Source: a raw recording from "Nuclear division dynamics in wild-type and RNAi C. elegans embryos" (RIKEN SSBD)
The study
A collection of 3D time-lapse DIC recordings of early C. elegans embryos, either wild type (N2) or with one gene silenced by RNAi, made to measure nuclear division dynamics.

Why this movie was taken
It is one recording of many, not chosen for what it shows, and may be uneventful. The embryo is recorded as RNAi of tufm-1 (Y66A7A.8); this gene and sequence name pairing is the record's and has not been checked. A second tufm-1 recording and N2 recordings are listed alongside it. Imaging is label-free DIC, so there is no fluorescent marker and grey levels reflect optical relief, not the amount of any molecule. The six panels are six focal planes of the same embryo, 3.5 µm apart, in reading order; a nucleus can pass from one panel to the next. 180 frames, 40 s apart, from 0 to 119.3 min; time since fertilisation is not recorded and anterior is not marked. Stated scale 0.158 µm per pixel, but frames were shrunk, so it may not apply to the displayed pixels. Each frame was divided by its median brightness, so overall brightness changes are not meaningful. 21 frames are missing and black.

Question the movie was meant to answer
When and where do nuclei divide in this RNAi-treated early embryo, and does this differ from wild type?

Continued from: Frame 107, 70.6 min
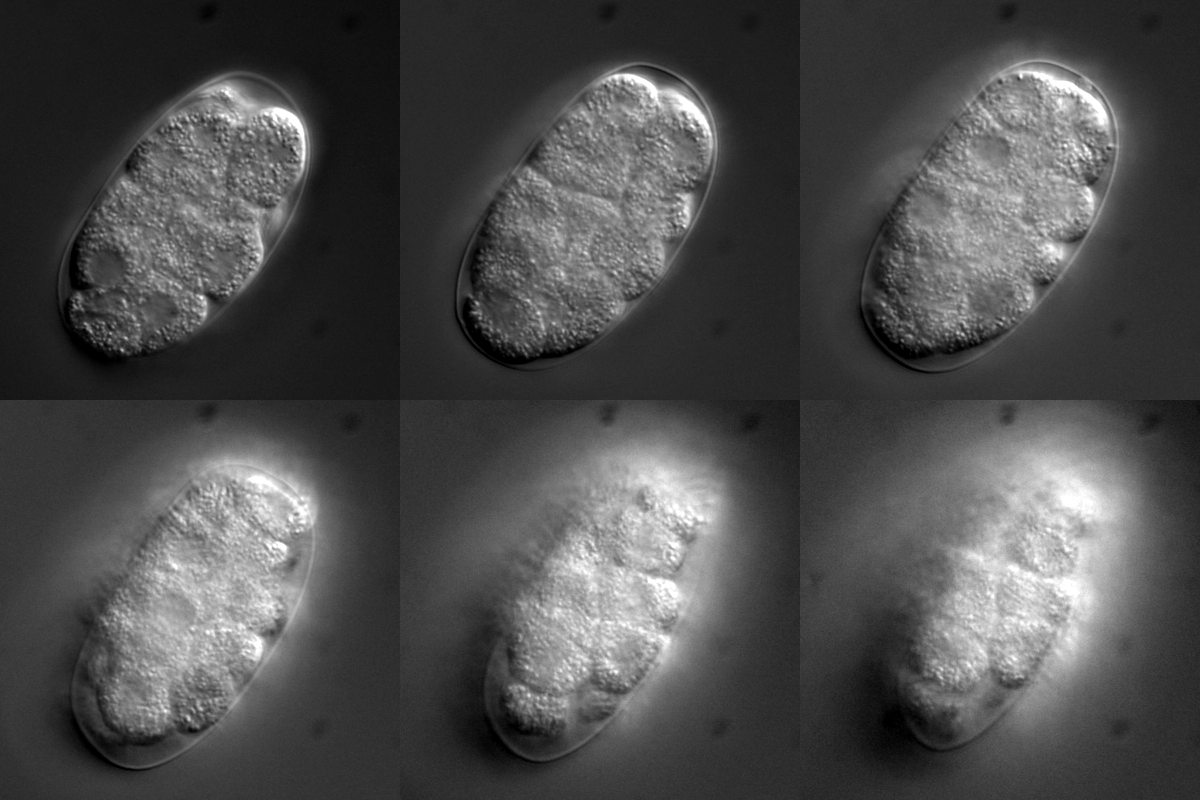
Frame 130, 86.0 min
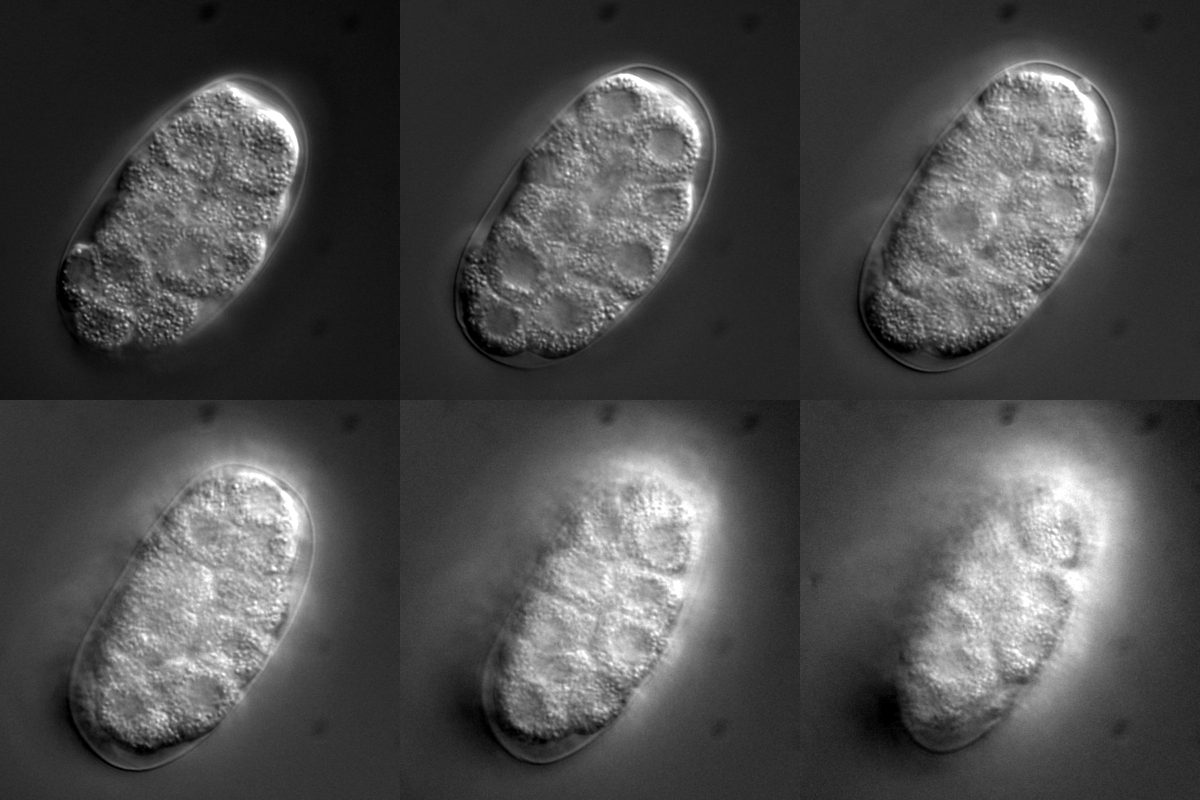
The sixteen AB cells finish cytokinesis and return to interphase, MS's daughters take their turn in mitosis, and one E daughter begins to sink inward. By 73.3 min the flank clefts soften and small discs appear in the lobes. These nuclei enlarge through 76–78 min and remain clear at 86.0 min, so AB's next round has not visibly begun about 15 min after the last.

MSa, which can be followed from MS's cleavage, and a deeper cell that is probably MSp behave differently. Their large nuclei, clear at 76.0–78.6 min, are gone by 80.6 min, when both cells show rounded contours and sharp boundaries; by 86.0 min smaller compartments, some with discs, occupy this region. That fits mitotic rounding and division about 20 min after MS divided.

P3 has probably divided unequally by 72.6 min: a larger granular cell and a smaller one beside E's posterior daughter now bulge from the posterior end, probably D and P4. Ea and Ep stay in interphase. Ea's nucleus moves about 4 µm from just under the ventral surface toward the interior, while a dorsal nucleus at the same level barely shifts. In wild type, gastrulation starts at the 26-cell stage, when these two cells internalise by apical constriction [PMC10081768]; the movement fits its onset, though myosin is invisible. No gross arrest is evident.

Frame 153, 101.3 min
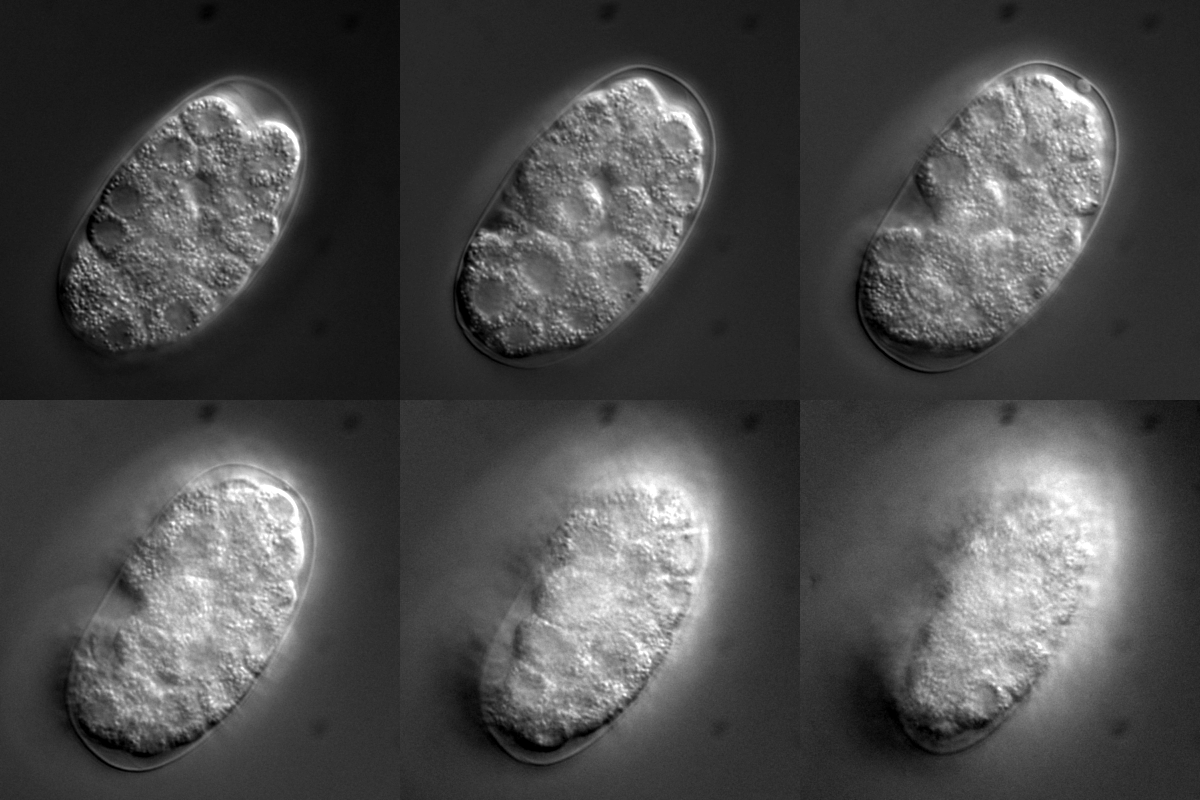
E's daughters sink into the embryo and Ea then divides, while the sixteen AB cells probably pass through their next mitosis, taking AB toward thirty-two cells. Ea's nucleus moves a further 4 µm inward to about the embryo's centre by 95 min, and Ep's also moves inward. The ventral surface below them draws into a notch some 7 µm deep by 101.3 min. This fits ingression of the gut precursors, although complete covering by neighbours is not seen and rounding of neighbours may deepen the notch. Ea rounds up by 96.0 min and loses its nucleus by 98.6 min, and a smaller compartment with a disc replaces it by 101.3 min. It therefore divides roughly 36 min after its birth, twice its mother's cycle; Ep's nucleus is still clear.

In the deep flank, AB discs still visible at 86.0–88.6 min are lost as cells round up from about 91 min; some anterior nuclei last until 91.3 min, and sharp clefts and small lobes reach the anterior end at 93.3–94.6 min. Smaller cells with small, clear nuclei then fill the anterior half by 98.6–101.3 min, although individual divisions cannot be counted. The round centres near 93 min, about 23–24 min after the last and longer than the earlier roughly 16–17 min; AB cycles lengthen in wild type too, so this alone does not reveal an RNAi effect.

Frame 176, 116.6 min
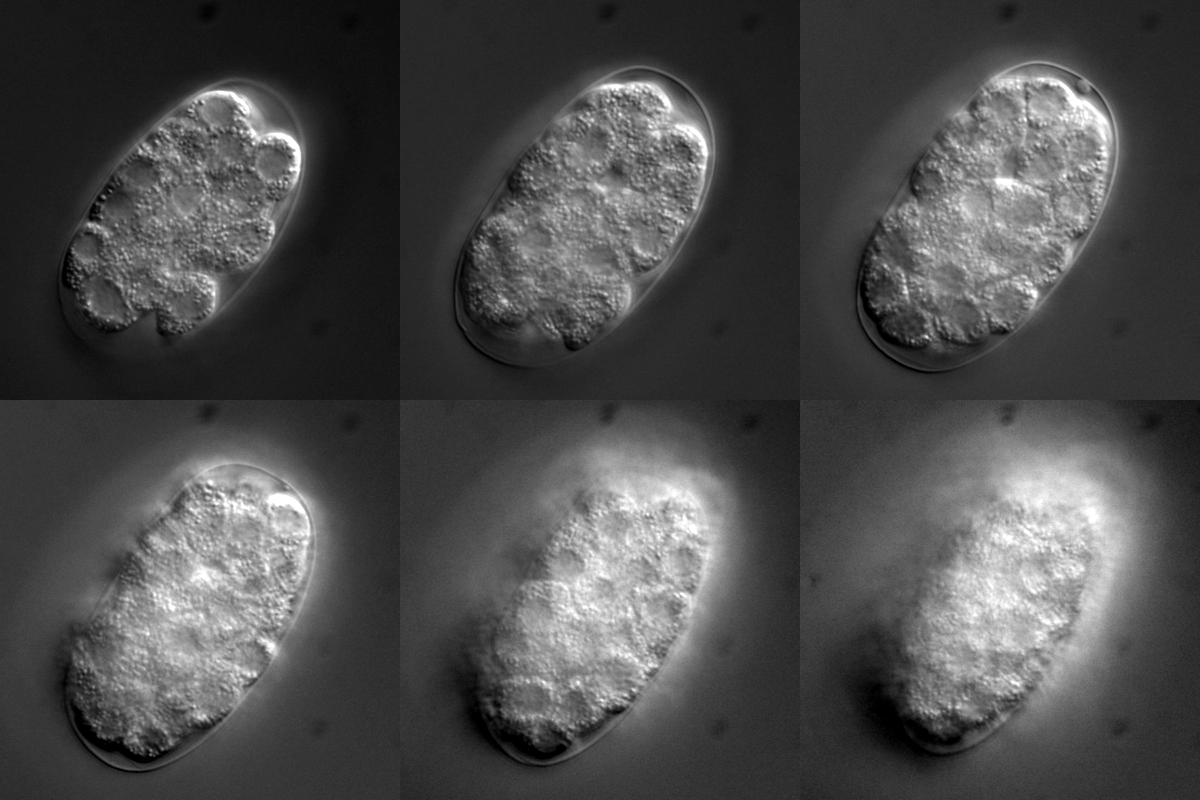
The posterior, non-AB cells take their turn dividing while most AB descendants remain in interphase. Ep's large nucleus, now near mid-depth, is clear at 102.0 min and lost by 103.3 min, about five minutes after Ea's and some 41 min after its birth, so Ep has probably entered division. Other large posterior nuclei seen in one plane at 101.3 min are lost there by 106.6 min, and by 109.3 min smaller discs line the posterior margin, fitting reformed daughter nuclei. C descendants are likely contributors, but I cannot trace them. A shallow posterior cell rounds up around 105 min but holds a disc by 106.6 min, so its mitosis is not established.

The mid-embryo notch on the ventral side shallows from about 106.6 min, is still some 4 µm deep at 109.3 min and has closed by about 116 min. Neighbours are probably sealing over the ingressed E cells through actomyosin-driven movement, although relaxation after mitosis would look similar.

Anterior nuclei stay small and many remain clear, with no obvious AB round about 23 min after the last, compatible with lengthening cycles. By 116.6 min a deep posterior cleft separates two rounded cells, one with a clear nucleus and the other with a fainter one. The second may be entering mitosis, but a new division is not established. Proliferation continues without general arrest.

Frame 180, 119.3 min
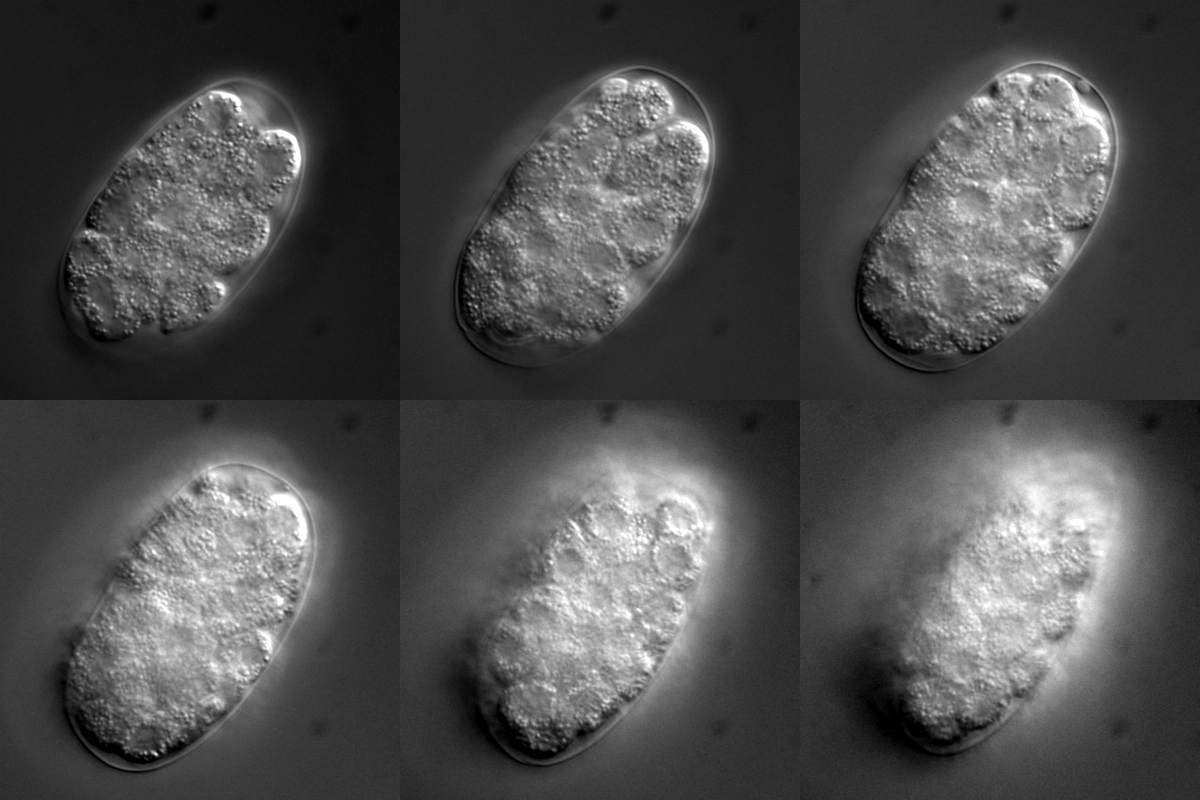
The AB descendants near the shallow surface are probably entering their next mitosis, about 25–26 min after the round centred near 93 min. Several clear nuclei there at 116.6 min fade through 118.6 min and are mostly lost by 119.3 min, while a sharp cleft deepens between two rounded anterior cells. Mitotic rounding with envelope breakdown fits. However, nuclei sharpen in deeper planes over the same minutes, so some may simply have sunk, and no new division is established.

The posterior cleft narrows and its lobes spread together, which favours relaxing contacts. The clear posterior nucleus also softens, so its cell could be in prophase, but cleavage is not seen.

The recording ends with the embryo still proliferating. Early divisions kept the order AB before P1, then AB, EMS and P2, with lengthening AB cycles, a much longer E-daughter cycle and no general arrest. If the intended gene was silenced, maternal mitochondria or incomplete knockdown could explain the mild outcome.

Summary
The one-cell embryo turns cortical and microtubule forces into unequal, lineage-timed divisions. Scattered contractions resolve into a pseudocleavage furrow by 4.0 min, and the pronuclei meet posteriorly at 5.3 min. The joined pronuclei centre and turn by 8.0 min, their envelopes fade by about 8.7 min, and cleavage at 11.3–12.0 min yields a larger AB and smaller P1. AB furrows at about 25 min and P1 about two minutes later, giving four cells by 28.0 min. ABa and ABp divide at about 38.7 min, EMS at 43.3 and P2 at 47.3, making about eight cells. AB's descendants then divide again at about 53, 70 and 93 min, with another round possibly starting near 119. MS cleaves at 60.6 min, E by 62.0, C at 65–67 and P3 probably at 71–72. Ea and Ep then move inward from the ventral surface as gastrulation begins, and lose their nuclei at about 98 and 103 min, after a cycle roughly twice E's. Between rounds, rounded cells spread into broad contacts and nuclei reform. In wild type, PAR polarity and cell-cycle regulators set early timing, though neither is visible here.

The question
Partly answered. Division timing and position are clear to about eight cells: the first cleavage lies posteriorly (12.0 min), AB leads P1 (24.7–28.0 min), then ABa/ABp, EMS and P2 follow in order (38.7, 43.3 and 47.3 min). MS, E, C and probably P3 can be followed through one further division; beyond that, crowding, 3.5 µm plane spacing and missing frames leave most daughters untraced apart from Ea and Ep. Order and geometry look wild-type, with no general arrest. Judged by bursts of cell movement, AB's cleavage to the 16-to-32 AB round takes about 69 min here, against about 68–76 min in four N2 recordings and 72 min in the second tufm-1 recording, so no slowing is detectable. A small effect cannot be excluded without recorded temperature, more replicates, cell-by-cell tracing, and proof of which gene was silenced and how far.

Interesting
1. AB rounds lengthen, from roughly 14 to 17 and then 24 min. The same bursts in N2 lengthen similarly, from about 13–16 to 24–27 min, so this is probably the normal programme and gives no sign of an ATP limit. The trend is fairly secure; the N2 bursts were matched by their pattern, not cell by cell. Test: lineage tracing with histone–GFP at fixed temperature, in N2 and verified RNAi embryos, with an ATP sensor.

2. Shallow AB granddaughters sit anterior to deep sisters at 40.0 min. With ABp dorsal, the shallow side would be left if images are unmirrored and the first panel faces the viewer, matching wild-type handedness. Moderately confident. Test: confirm optical orientation, then image cortical myosin flow, which skews ABa and ABp in wild type [PMC7394549].

3. Strong folding at 0.0 min nearly isolates an anterior lobe in deep planes, then resolves by 4.0 min. This could be vigorous normal pseudocleavage, unusually high contractility or compression. The folding is certain, abnormality unproven. Test: compare furrow depth and NMY-2–GFP across N2 and RNAi embryos under identical mounting.

